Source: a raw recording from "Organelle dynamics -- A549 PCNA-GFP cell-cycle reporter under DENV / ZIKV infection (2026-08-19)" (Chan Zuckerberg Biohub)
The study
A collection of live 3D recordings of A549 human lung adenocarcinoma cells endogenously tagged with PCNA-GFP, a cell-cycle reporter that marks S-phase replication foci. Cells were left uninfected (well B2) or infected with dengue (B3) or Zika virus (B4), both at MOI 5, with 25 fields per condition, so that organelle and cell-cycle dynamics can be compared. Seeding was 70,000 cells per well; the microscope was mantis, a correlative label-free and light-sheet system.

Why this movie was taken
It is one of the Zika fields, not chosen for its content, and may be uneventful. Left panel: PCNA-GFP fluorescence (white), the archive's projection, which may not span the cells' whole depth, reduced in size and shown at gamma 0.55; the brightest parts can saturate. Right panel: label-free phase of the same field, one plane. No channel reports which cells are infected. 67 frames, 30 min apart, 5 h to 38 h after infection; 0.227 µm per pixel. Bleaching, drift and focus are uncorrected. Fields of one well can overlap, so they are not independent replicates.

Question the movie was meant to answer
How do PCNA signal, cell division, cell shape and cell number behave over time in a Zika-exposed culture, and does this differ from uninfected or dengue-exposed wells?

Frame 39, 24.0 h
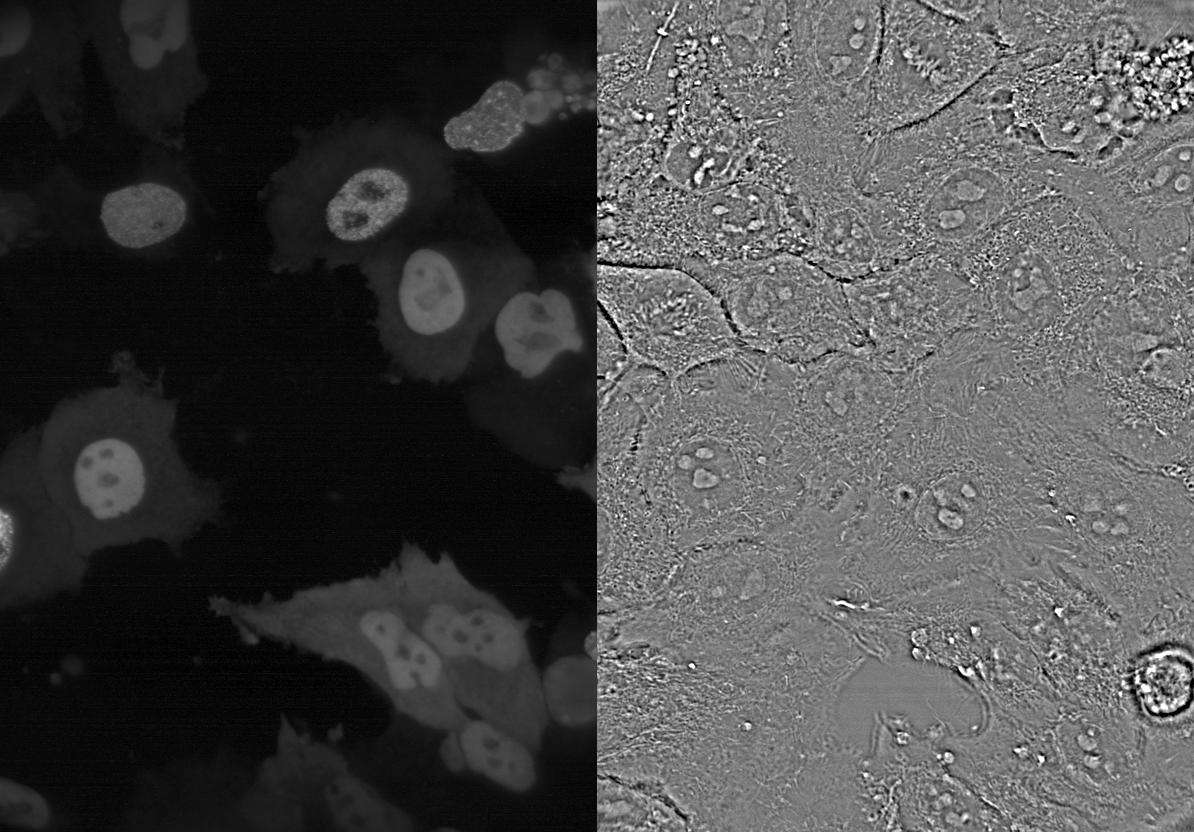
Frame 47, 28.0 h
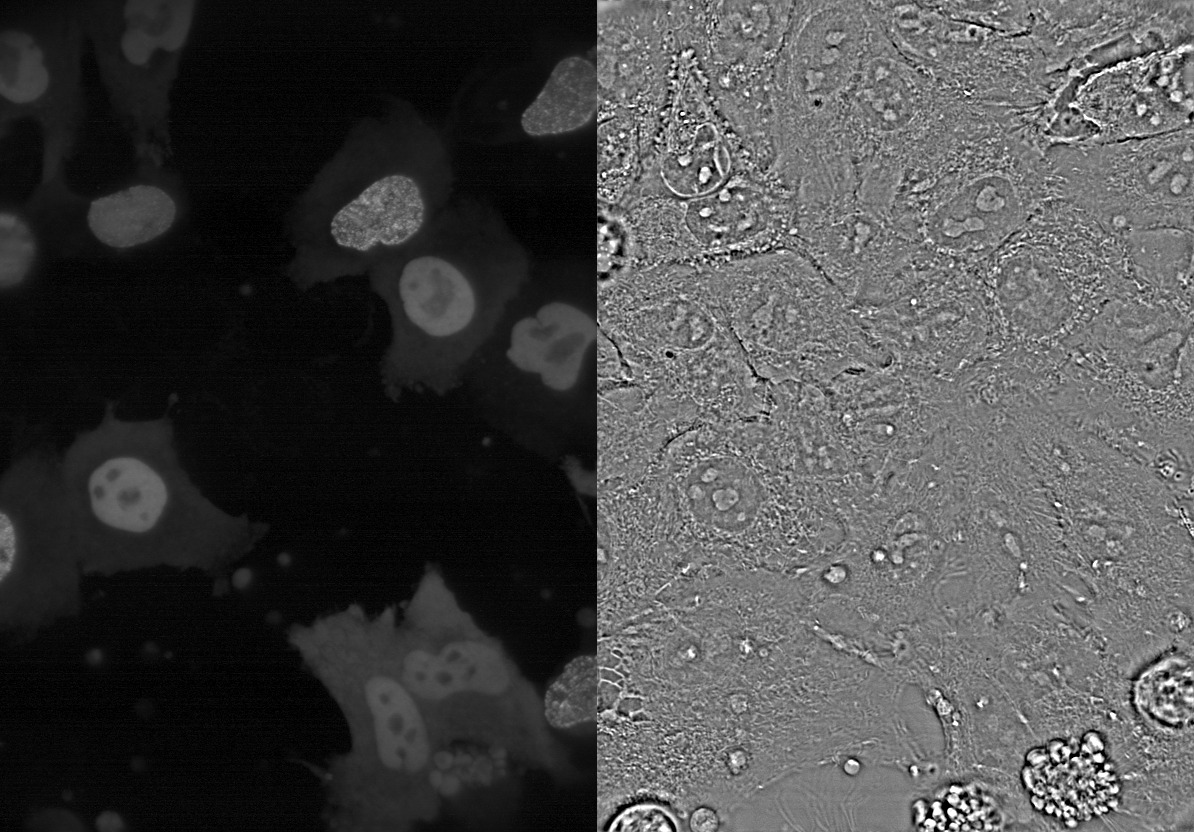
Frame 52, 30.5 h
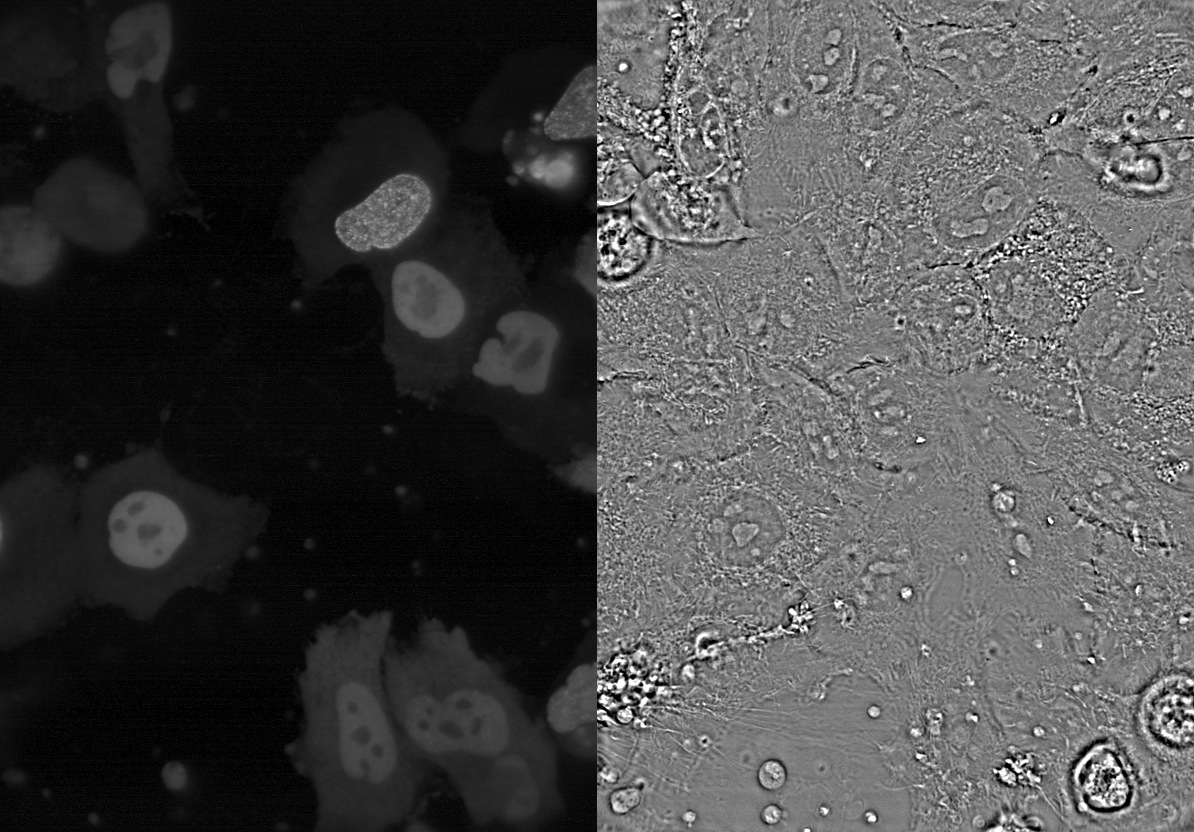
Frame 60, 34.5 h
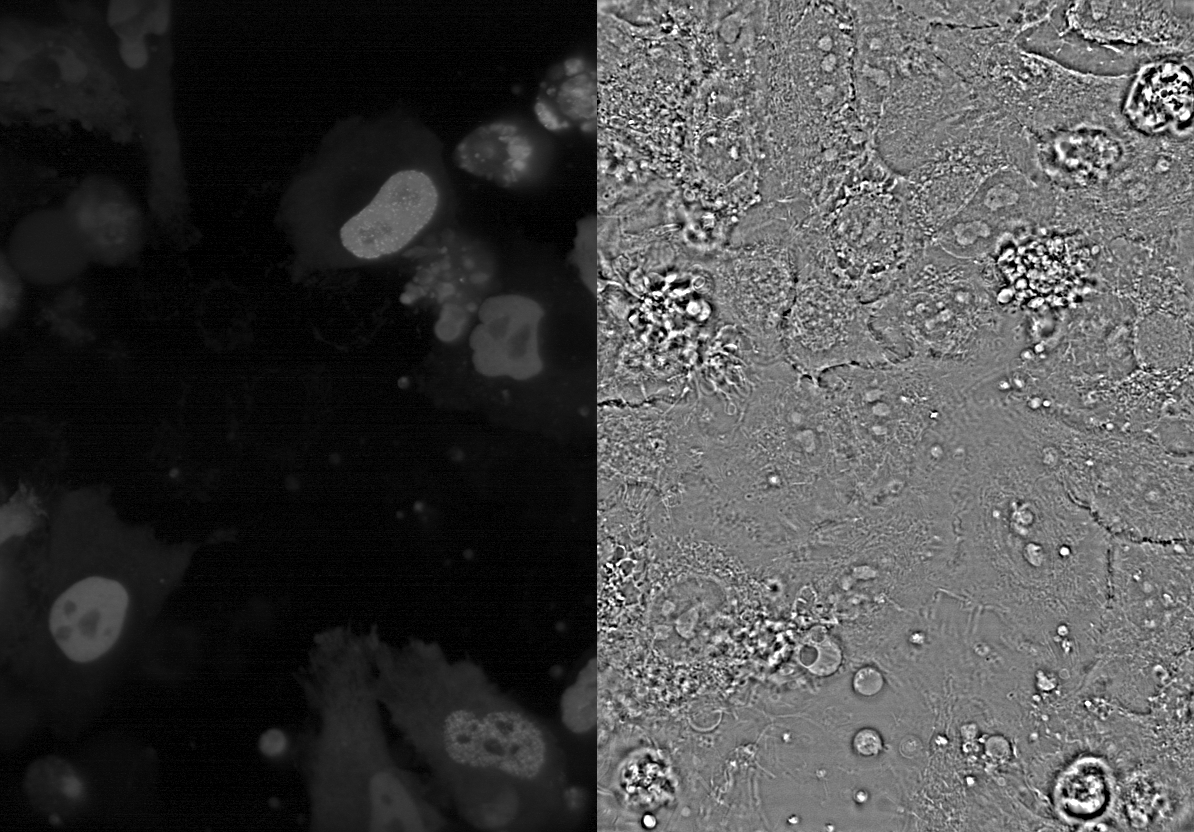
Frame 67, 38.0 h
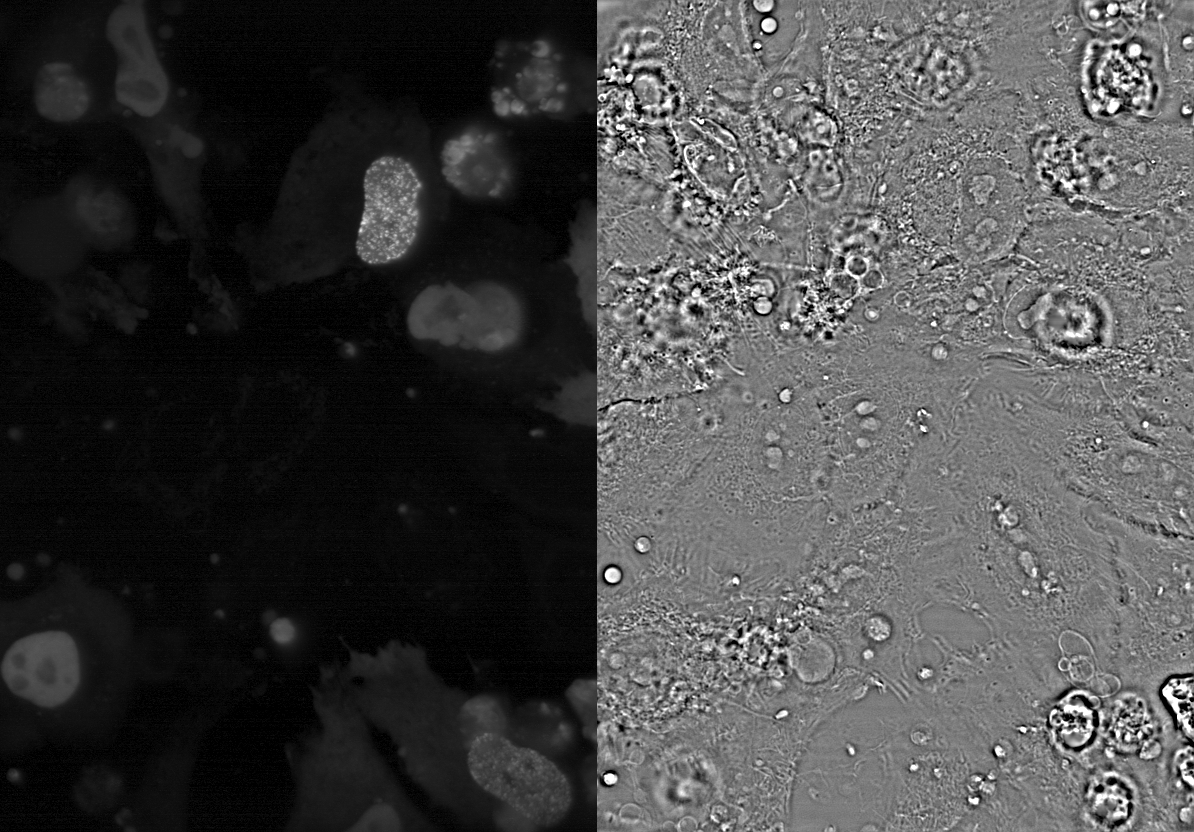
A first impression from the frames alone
A replicating nucleus clears nearly all PCNA foci, then refills within about an hour without mitosis. Seen: foci are abundant to 34.0 h. At 34.5-35.0 h the nucleus is smooth with a few fine dots, and small dark nucleolar zones reappear, much like nuclei that had finished S phase earlier in this movie. By 35.5-36.0 h it is full of sharp foci again and stays so to 38.0 h. The nucleus keeps its size, its position and most of its nuclear PCNA. Known: in S phase, foci coarsen late and then vanish into G2, and a return normally requires mitosis and G1. Inference: a whole-nucleus replication pause with restart, re-replication after S-phase exit, or clamp loading at damage. The return of the nucleolar zones makes a focus artefact less likely and a true clearing more likely.

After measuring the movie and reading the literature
DNA-copying sites vanish, then reappear mid-S phase
In 2 of 93 tracked DNA-copying nuclei, nearly all visible copying sites faded for about one to two hours and then came back without cell division, which looks like a pause and restart of DNA replication, although DNA synthesis itself was not measured.

PCNA gathers in bright foci where DNA is copied. In this Zika-exposed field a nucleus entered S phase at 22 h and reached a mid-S pattern. At 34.5 and 35.0 h nearly all foci contrast was gone; by 35.5 h it was back, and it coarsened to the end. No mitosis intervened. DNA synthesis, damage and DNA content were not recorded, so calling this a replication pause is inference.

The clearing is real in the pixels. Texture fell from 0.189 to 0.084 and 0.074, this nucleus's pre-S level, then returned to 0.194. Nuclear PCNA stayed nearly constant and the dim pool rose. Another S nucleus kept its foci in the same frames. The archive projection may not span the nucleus, and the target's edge gradient dropped somewhat (0.287 to 0.232), so a depth change of this one cell is unlikely but not excluded. Peak number fell only from 67 to 31, so faint dots persisted.

Of the first reader's options, a pause fits best. Fine pattern before and after the gap correlates at 0.31 against nulls of 0.16-0.18. A dengue-exposed nucleus shows S foci, four cleared frames (21.5-23.0 h), large late-S clumps, then S exit at 25.5 h: one S phase, interrupted. There the same-place test was not above null, nor was its uninterrupted control pair, so return to the same places is shown in one of two clear events.

Clear events are 2 of 93 automatic S tracks: 2 of 67 exposed and 0 of 26 uninfected. Chance alone would put both in exposed fields about half the time. Viewing every remaining flag showed ordinary early-to-mid-S softening in six of seven, but one uninfected nucleus, cut by the image edge, had a partial dip (0.180 to 0.117 to 0.205), comparable to a partial dip in another Zika field. No virus effect is shown, and neither cell's infection status is known. The touching cell collapsed as the seed's foci vanished; with one case this may be coincidence.

The record does not mention this and has no paper. The nearest opened work shows hydroxyurea dissolving PCNA foci and washout restoring them, with S phase completed (PMC11765805); spontaneous fluctuations in DNA synthesis rate are also known (PMC6436092). What remains new is modest: two undrugged, near-complete, reversible clearings in single cells. Raw stacks, EdU, RPA and gamma-H2AX imaging, and scoring all 75 fields would settle it.

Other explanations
1. S exit then re-replication, about 8%. For: the gap looks like G2. Against: no coarse late-S stage before the gap in the seed; pattern kept across it; in the dengue nucleus late S follows the gap. Test needed: DNA content, Cdt1/geminin; not available.
2. PCNA loading at damage after S, about 8%. Against: density and partly the places match earlier foci. Test needed: damage marker; not available.
3. Projection, depth or local blur, about 7%. For: archive projection may not span the nucleus, edge gradient falls by about a sixth to a fifth. Against: other nuclei in the frame unchanged, crisp residual dots, dim pool rises, two and four consecutive frames in the two events. Test needed: raw z-stack; not available.
4. PCNA binding change without a stop in synthesis, about 6%. Not testable.
5. Nucleus replacement or splice, under 1%. Excluded in practice by shape, nucleoli and registration.
Triggers, all untested: checkpoint or nucleotide shortage; the touching cell that collapses at f59-60 (n=1, may be coincidence); viral stress; imaging stress. The B4_0119 partial dip is also at frame 60, but other S nuclei in both fields kept foci, against a well-wide cause.

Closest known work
Nearest opened: PMC11765805 (selected passages): in HeLa, PC3 and DU145, hydroxyurea removes PCNA foci in minutes; washout restores them in the same cells; HeLa cells then finish S and divide. Same: whole-nucleus loss and prompt return. Different: drug-induced. Left as new: two undrugged single-cell cases lasting about 1 and 2 h.
PMC6436092 (opened at selected passages; abstract): stochastic endogenous replication stress gives ATR-triggered CDK2 dips that change the global DNA synthesis rate in unperturbed S. Same: spontaneous single-cell slowing. Different: no PCNA clearing in the passages read.
PMC5464964 (opened at selected passages): endogenous PCNA granularity rises through S to a maximum at its end; no mid-S clearing in the passages read.
PMC6914801 (abstract only): ATAD5 removes PCNA from stalled forks and promotes restart.
PMC10653888 (abstract only): PKR-driven eIF2a phosphorylation in dengue and Zika infection; translation arrest only after DENV4; no replication readout.
PMC7619400 (abstract only): checkpoint prevents PCNA/RFC depletion.

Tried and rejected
- Field-wide focus or drift: rejected by in-frame controls. Depth change of this one nucleus not fully excluded.
- Nucleus replacement: rejected.
- Dip search gave ten flags; a stricter two-sided test kept three: the seed, dengue track 69, Zika B4_0119 track 196. It re-found the seed.
- The other seven flags were then viewed. Six are the ordinary softening from early to mid S. One, uninfected B2_0059 track 39, is an edge-cut nucleus that softens gradually (0.180 to 0.117 over f62-66, 0.205 in f67) with foci visible. It is milder and slower than the seed but resembles the weak B4_0119 dip (0.177, 0.092, 0.185). Partial dips are therefore 1 exposed and 1 control, and I no longer count B4_0119 as a repeat.
- Same-place test in the dengue nucleus: not above null, uninformative.
- Virus dependence: not supported.
- A check registration had no null; replaced by a check.
- Limits: tracks fragment, so 93 is tracks and not unique cells, and events may be missed; fields of a well may overlap.

